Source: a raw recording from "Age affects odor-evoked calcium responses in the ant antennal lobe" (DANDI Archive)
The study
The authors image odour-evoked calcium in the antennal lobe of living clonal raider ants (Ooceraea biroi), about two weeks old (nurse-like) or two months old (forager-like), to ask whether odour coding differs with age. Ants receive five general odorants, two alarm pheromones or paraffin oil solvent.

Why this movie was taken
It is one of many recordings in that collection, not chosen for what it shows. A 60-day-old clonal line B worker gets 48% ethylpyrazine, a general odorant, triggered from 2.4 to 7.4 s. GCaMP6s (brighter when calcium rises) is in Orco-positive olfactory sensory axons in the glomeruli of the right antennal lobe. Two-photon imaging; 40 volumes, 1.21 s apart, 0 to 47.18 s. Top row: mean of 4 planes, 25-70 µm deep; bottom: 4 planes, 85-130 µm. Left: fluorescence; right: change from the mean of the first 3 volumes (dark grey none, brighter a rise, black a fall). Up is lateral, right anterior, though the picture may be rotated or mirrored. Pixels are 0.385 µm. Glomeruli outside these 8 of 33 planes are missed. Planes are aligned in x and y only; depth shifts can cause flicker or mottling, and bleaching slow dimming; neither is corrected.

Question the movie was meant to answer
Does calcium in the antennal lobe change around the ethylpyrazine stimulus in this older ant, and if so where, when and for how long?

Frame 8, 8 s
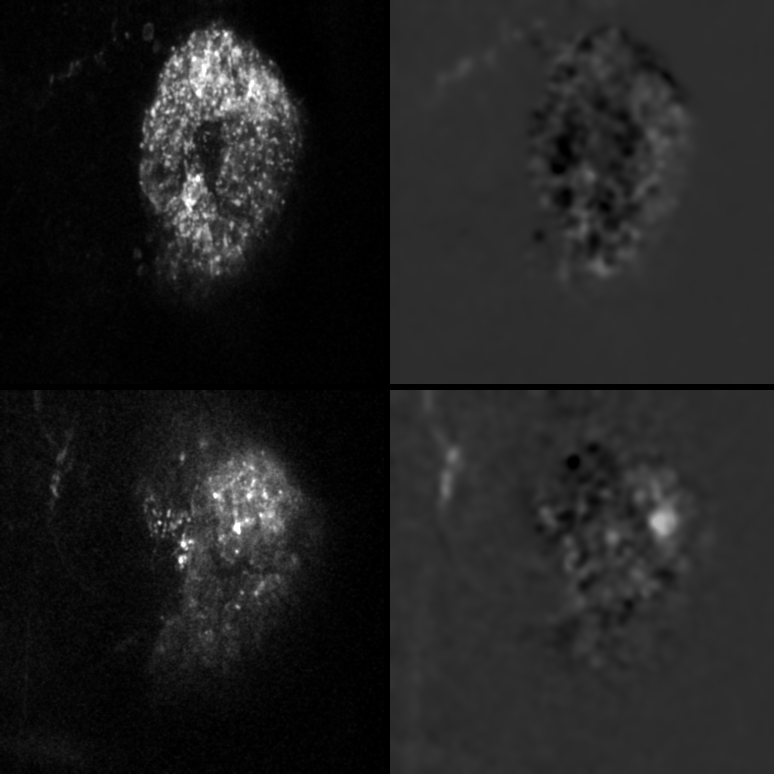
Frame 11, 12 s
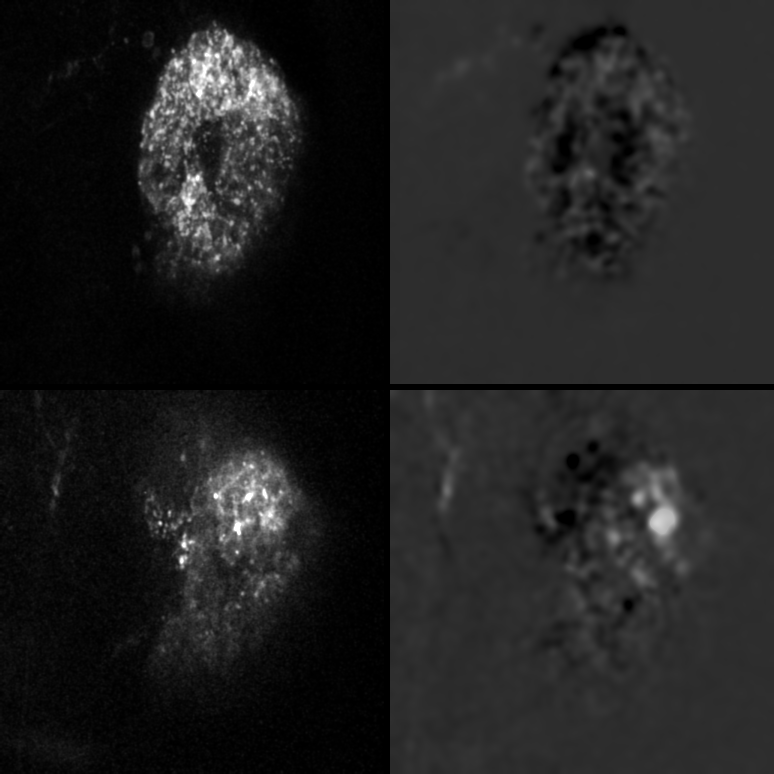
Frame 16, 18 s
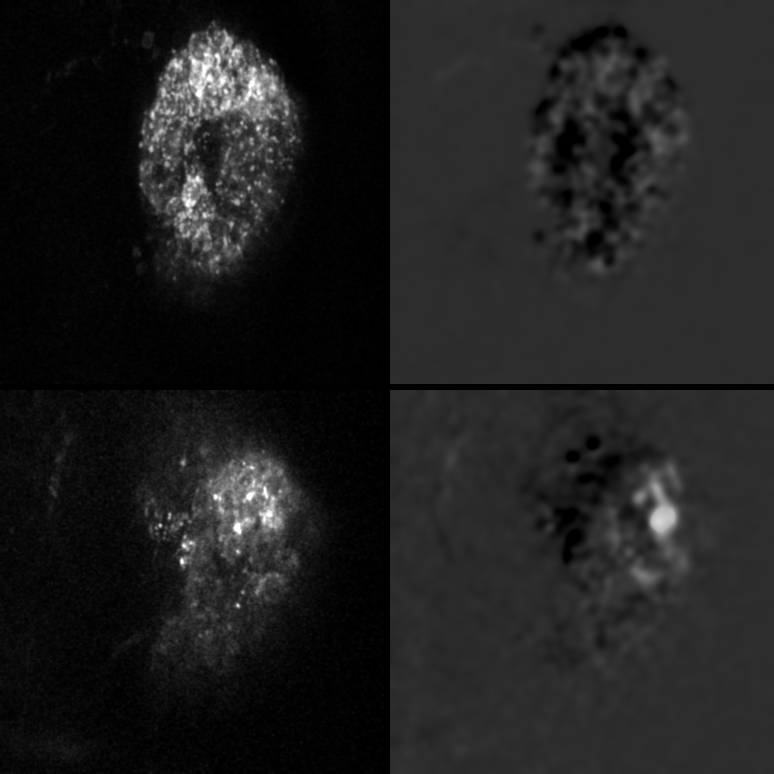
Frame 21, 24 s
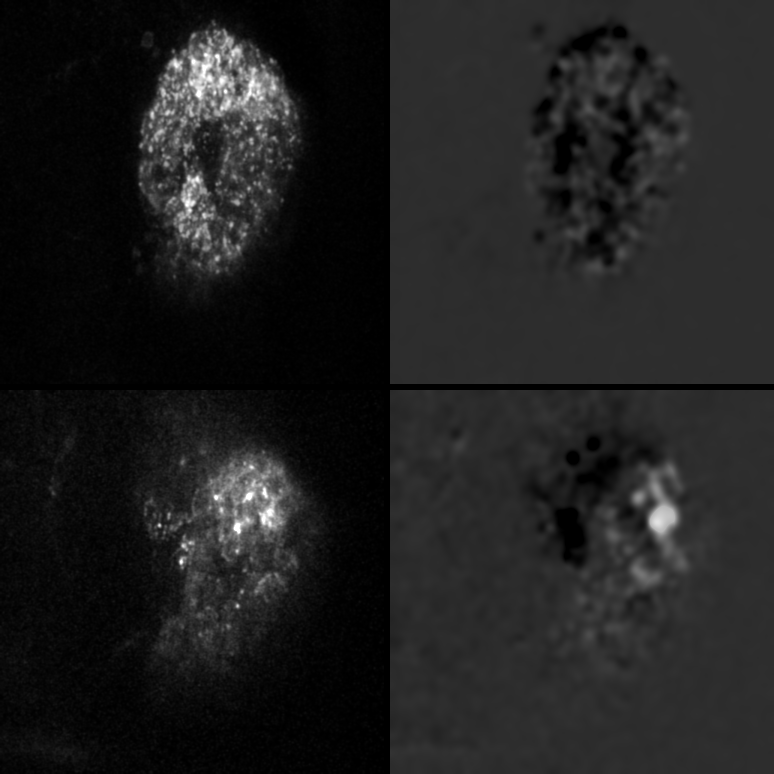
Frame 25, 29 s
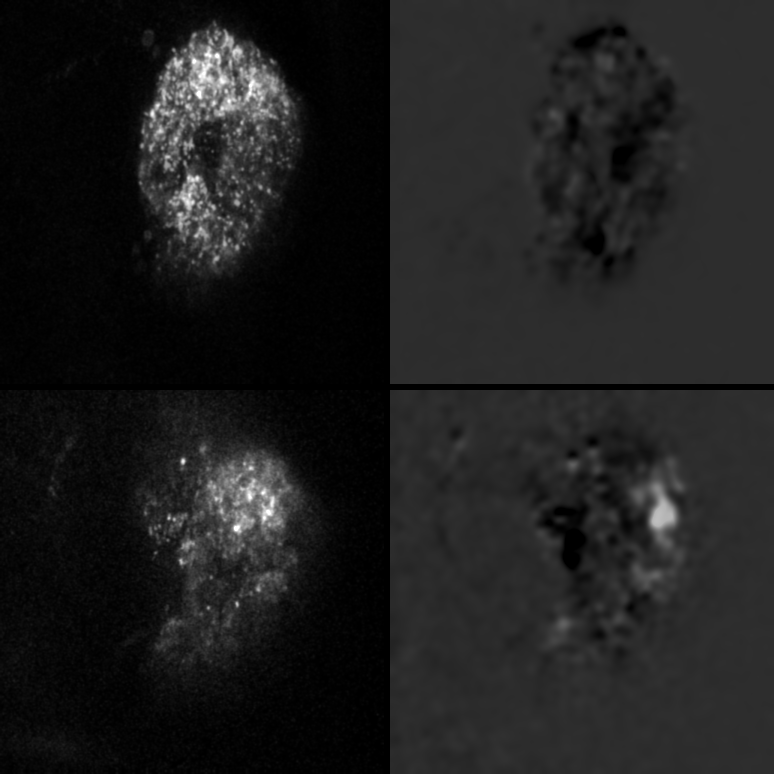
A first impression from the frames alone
One glomerulus-sized axon patch rises late, peaks long after the odour trigger and is still raised about 40 s after it. Seen: no compact rise at 4-6 s; a patch appears at 7 s, strengthens through 8-12 s, is strongest at about 19-24 s, then shrinks and dims slowly but is still the main compact rise at 47 s. It keeps its place through several depth jogs that flip the lateral puncta from dark to bright. Established: GCaMP6s alone decays within seconds, so indicator kinetics do not explain the plateau. Inference: calcium entry into these Orco-positive terminals continues well beyond the trigger, through lingering odour, weak adaptation or slow clearance. It could act as a lasting trace of an odour encounter. A lasting depth shift may inflate it.

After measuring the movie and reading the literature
Ant smell-nerve endings glow long after odour pulse
After a 5-second puff of strong ethylpyrazine, one small patch of smell-nerve endings brightened for about 40 seconds in three of four recordings from older ants, but in the fourth, a second recording from one of those ants, it was barely detectable.

The central tests are missing: all 33 planes registered in depth, an inert co-label, solvent in this ant, and an odour monitor. One available test was unfavourable. The same ant's second ethylpyrazine recording shows only a weak rise at the matching place (0.32 relative to its surroundings, against 0.95 in the main movie), hardly above the 0.23 of its alarm-pheromone trial. So the strong, long patch is seen in 3 of 4 ethylpyrazine recordings, one in each of three old ants.

In the main movie the patch is real. It starts rising at about 6-7 s, reaches a smoothed peak near +150% at 20 s and still averages +73% in the last four volumes. At frames 16-22 nothing else in the lobe of the same size exceeds 0.50, against 1.24. By frames 37-40 it is 0.61 and another area reaches 0.74, so its lead at the end is not unique.

'Late' overstates it. The olfactometer adds a 3 s delay, a fibre outside the lobe brightens at 4.8 s, and the patch is about four fifths risen by 12 s. The length is what is unusual.

Depth drift is the main technical worry, because the picture averages four planes 15 µm apart without depth correction. In the main movie the late frames most like baseline have the higher patch signal (1.00, against 0.76 in the least similar), and in one other ant late frames match baseline at 0.97-0.98 while the spot stays at 1.46. Yet the solvent movie has a left-edge spot of similar height that also survives this test; it switches on in one volume and jumps about. Drift could therefore still shape the tail. The solvent movie has no anterior patch in frames 10-22, but it is one recording from another ant.

Indicator decay of seconds (established knowledge) cannot give fitted decays of 36 and 57 s or, in one partly clipped ant, none. The cause is untested: odorant retained in tubing or on the antenna, weak adaptation, and slow calcium removal all fit. The fibre returns to near or below baseline by 24-28 s in 4 of 4 ethylpyrazine movies, which argues against full-strength lingering odour, but its identity and sensitivity are unknown. A memory-like function is speculation; in flies, lasting receptor-axon signals did not predict past odour identity.

The source paper counts ethylpyrazine responses from an early window and plots traces for glomeruli that ethylpyrazine does not activate. Prolonged receptor-axon calcium is known in flies. What remains is a longer example in ant axons: ordinary in kind, modest in interest.

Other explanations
1. Depth drift or plane averaging. About 12% as the whole cause in the main movie, about 30% as a sizeable part of its tail. For: the movie averages 4 planes 15 µm apart aligned only in x and y; the raw patch trace correlates 0.70 with an out-of-patch component; the solvent movie's left spot is long (+1.5 to +1.6), stands above 99.9% or more of its lobe and stays at 1.95 in its best-matched late frames, so passing my two tests does not by itself prove calcium. Against: smooth onset at the odour time in 3 ants, while the solvent spot jumps on in one volume; well-matched late frames in rec_16037431. Fast-jitter coupling was weak (-0.44, 0.25, 0.04) and the correction built on it is crude.
2. Residual odorant in tubing, cuticle or sensilla: 40-50%, compatible with the main explanation. For: 48% source. Against: fibre recovery in 4 of 4, with its identity unknown.
3. Indicator kinetics alone: under 5%.
4. Calcium overload or preparation damage: about 10%. No young-ant movie was available.
5. Spontaneous slow activity: about 3%.
6. Weak presynaptic inhibition or network facilitation: about 15%, untestable here.

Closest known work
Nearest opened: PMC5960692 (passages). Drosophila ORN axon calcium has on, off and prolonged classes after 10 s odour (medians 25, 44, 27%), most positive responses reaching baseline within the 20 s recording; post-stimulus ORN patterns did not predict past odour identity. Same compartment and phenomenon. What is left as new: ant axons, ethylpyrazine, and a time scale of 40 s or more.
PMC11265976 (opened in large part): same animals and odour; counts but no ethylpyrazine duration found.
PMC4994068 (passages): intense odour prolongs fly OSN firing seconds past offset, sharpened at terminals by GABA receptors; shorter, voltage imaging.
PMC2841603 (passages): ant projection neurons return over several seconds, some with prolonged tonic parts; different cells.
PMC6038709 (abstract and introduction): CALX inhibition affected calcium recovery after the odour response in fly OSNs; a mechanism lead only.
Recalled leads not found: supersustained fly OSN responses and ultra-prolonged mosquito CO2-neuron activation.

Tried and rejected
Earlier-trial residue as the reason for the weak same-ant repeat: patch-to-lobe baseline ratio 0.91 there and 0.87 in the main movie, so no clear pre-elevation, but baseline is brighter everywhere and trial order unknown. Bleaching or whole-lobe gain: rest of the lobe is nearly flat. Singular-component depth correction: too weak and crude to use. Depth-matched late frames: supports the signal in main and rec_16037431, is uninformative in rec_16043305 (late similarity never above 0.80), and also keeps the solvent left spot, so it is not decisive alone. Two claims in my first version were too strong and are withdrawn: '3 of 3 repeats', and that similar drift in the heptanol trial made no patch (outside-patch similarity there fell only to 0.85, less than the main movie's 0.75). Full 33-plane registration not possible.

